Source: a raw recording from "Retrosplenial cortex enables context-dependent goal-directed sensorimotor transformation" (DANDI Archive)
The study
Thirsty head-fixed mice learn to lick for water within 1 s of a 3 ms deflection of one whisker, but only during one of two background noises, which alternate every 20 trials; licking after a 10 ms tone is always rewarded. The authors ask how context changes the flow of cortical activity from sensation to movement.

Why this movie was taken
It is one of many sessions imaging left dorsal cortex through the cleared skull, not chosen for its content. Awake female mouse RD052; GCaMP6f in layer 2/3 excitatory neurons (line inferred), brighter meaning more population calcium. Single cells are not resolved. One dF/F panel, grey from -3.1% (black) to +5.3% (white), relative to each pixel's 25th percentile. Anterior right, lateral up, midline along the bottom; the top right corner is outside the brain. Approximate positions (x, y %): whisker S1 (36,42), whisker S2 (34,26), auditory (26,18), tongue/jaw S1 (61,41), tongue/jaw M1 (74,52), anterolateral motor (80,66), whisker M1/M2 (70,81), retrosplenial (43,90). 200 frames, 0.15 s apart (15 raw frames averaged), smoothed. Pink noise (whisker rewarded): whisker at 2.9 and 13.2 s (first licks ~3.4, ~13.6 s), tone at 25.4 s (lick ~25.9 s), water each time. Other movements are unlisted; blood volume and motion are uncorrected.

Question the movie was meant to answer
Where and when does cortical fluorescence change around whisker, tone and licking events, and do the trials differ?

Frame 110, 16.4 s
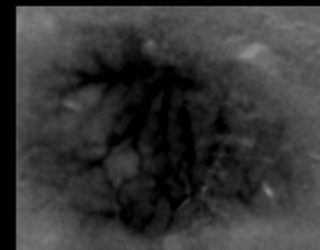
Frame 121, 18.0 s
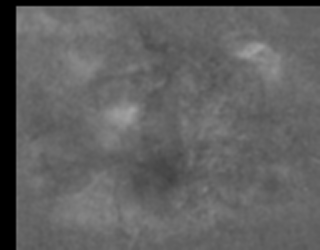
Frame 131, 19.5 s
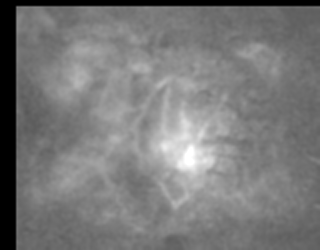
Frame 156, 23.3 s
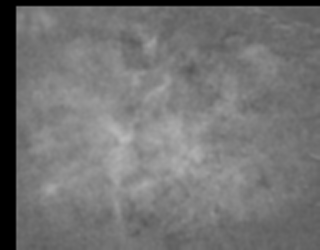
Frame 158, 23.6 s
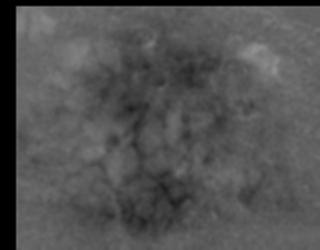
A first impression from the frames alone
A near-saturating limb-cortex burst at 19.5 s is not followed by arterial darkening. Seen: limb cortex brightens to near white at 19.5 s with the vessels in place and no black posterolateral patch. At 20.4 and 21.3 s the arterial branches still stand out bright, and they hold that contrast to about 22.6 s. The 22.6 s burst, which comes with movement signs, is followed within about 1.5 s by deep darkening, as are all three trials. The weaker 8.9 s burst also has no arterial darkening after it. Established: local activity normally recruits blood flow after about a second. Inference: a brief focal calcium burst is not enough, so the large dilation probably needs movement, arousal or longer and wider activity. The notes list cortical activity as an equal candidate trigger and do not use this contrast.

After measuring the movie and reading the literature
Still burst spares big arteries; thin branch dims
After one brief, bright patch of activity in the limb area of a mouse that seemed to be keeping still, the large brain arteries kept their brightness, while a thin vessel-like line through the patch dimmed about a second later; whether movement or simply more activity is needed for the large arteries to respond is not settled.

What is missing comes first: no file here offers matched bursts with and without movement, tracked body movement, or a reflectance channel. The cause of the contrast is therefore untested.

The observation holds. At 19.5 s the limb somatosensory cortex lights up for about half a second, outside any listed trial and without the skull glints that mark movement. The brightest pixels are clipped. The large arterial tree then stays as it is at rest: contrast 0.53 (sd 0.04) against 0.54. Counting the weaker 8.7 s burst, which carries slight motion, 2 of 2 such bursts are not followed by darkening, while 4 of 4 movement episodes are. The GFP mouse shows that the measure detects arterial darkening without calcium.

The inference cannot be decided. The still burst covers 4-17 times less cortex than the movement episodes and lifts the cortical mean by 0.13% against 0.81-2.16%. A response set by total cortical activity would barely touch the large tree. Yet scaled by the limb signal alone, a linear response predicts a fall of about 0.5, and none is seen; and the 8.7 s burst, half as wide as the smallest movement episode, gives none either. These two points favour a threshold or a movement requirement. Against a movement requirement, the motion-only model that works in the main movie (R2 0.81) does poorly in the others, and some weak, low-motion bursts in RD051 and RD047 precede moderate arterial falls. RD039's bursts with darkening all carry motion signs.

The first reader missed a possible local response. A thin, vessel-like line through the burst site loses contrast from 19.8 s, is lowest at 20.4 s and recovers by 21.6 s. It is seen again after 8.7 s; the maps correlate at r = 0.52 in limb cortex and 0.11-0.34 elsewhere. The delay suits local functional hyperaemia, which is my inference. Against it, the line also dips near 13 s, had risen above its earlier level before 19.5 s, and the trough map does not resemble the large-dilation pattern.

The parts of the source paper read do not discuss this. The nearest work opened, PMC10592480, images calcium and haemoglobin together and finds coupling consistent with a linear convolution; others tie large haemodynamic events to movement and arousal. What remains new is one clean contrast in one mouse and an uncertain local line. Sorting many bursts by area, duration and tracked movement, with reflectance, would settle it.

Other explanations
1. Large dilation needs movement or arousal (about 35% as main cause). For: 4 of 4 against 0 of 2 in the main movie; motion-only lag model R2 0.81, limb focal activity 0.05, and the latter wrongly predicts a fall after 19.5 s. Against: motion-only R2 elsewhere is 0.04 (RD052b), 0.13 (RD039), 0.39 (RD051), -0.48 (RD047), -0.65 (GFP), though the motion measure missed real movement in RD039; low-motion artery falls in RD051 and RD047. Movement and wide activity always coincide here.
2. Small dilation of the large tree hidden by recovery from 16.4 s (about 5%). Contrast had reached its resting plateau by about 19.2-19.5 s and stayed flat. The 8.7 s burst is more exposed to this, as contrast was still rising (0.39).
3. The burst is a display or motion artefact (under 3%): several frames, focal, no motion sign.
Separately, for the local track only: calcium texture, a vein or a subpixel shift (about 40%). For: its contrast drifts, dips near 13 s with no clear preceding burst, rises in some movements, and before 19.5 s was above its own 9-12 s level, so the fall is partly a return to rest; the trough map does not match the large-dilation pattern (limb r -0.02 after 19.5 s, -0.31 after 8.7 s).

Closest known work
Nearest: PMC10592480 (opened, passages read). Simultaneous wide-field neuronal and haemodynamic imaging in awake mice: paw regions activate with an associated haemodynamic response in locomotion, smaller twitches activate broader sensory regions, and HbT follows neural activity consistently with a linear convolution. Differs: real HbT measurement, no single focal burst set against a movement burst. Left as new: only this one-mouse contrast and the tentative local line.
PMC4922613 (opened, passages): local and global haemodynamic components, the global one correlating with pupil. Differs: visual cortex, no calcium.
PMC8802326 (opened, passages): fidgets and arousal drive much of spontaneous haemodynamics. A guide, no focal-burst test.
PMC9010417 (opened, passages): large HbT increases coincide with spontaneous walking. Differs: no neural signal.
PMC7556878 (not opened; search abstract): locomotion drives arterial dilation with calcium rises in pyramidal and nNOS neurons.
PMC12337775 (not opened; search abstract): dilation propagates along arteries by gap junctions.

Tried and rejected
Lag models: motion wins clearly only in the main movie; not used as general evidence. Automatic burst lists: printed output was cut off in RD047, so the rest of RD047 and GFP were not read; the motion measure missed RD039's movement, later seen in frames (21, 29) and glint (33). First trough measure had burst frames in its baseline; replaced in a check. Named large branches near the burst showed no fall. The local line was found by looking at a difference map, so null values on its own mask are biased; the 8.7 s map is the more independent check.
PROCESSING: 15-frame averaging (0.15 s) and 0.8 px smoothing could blur but not create a one-second local dip or hide second-long large dilations. Subtracting each pixel's 25th percentile explains why arteries look bright at rest: their baseline lies towards the dilated state, so 'bright' means less dilated, not active. Clipping lowers the 19.5 s peak. Projection from depth through skull mixes calcium and blood. The 30 s excerpt of a long session allows one clean event only.

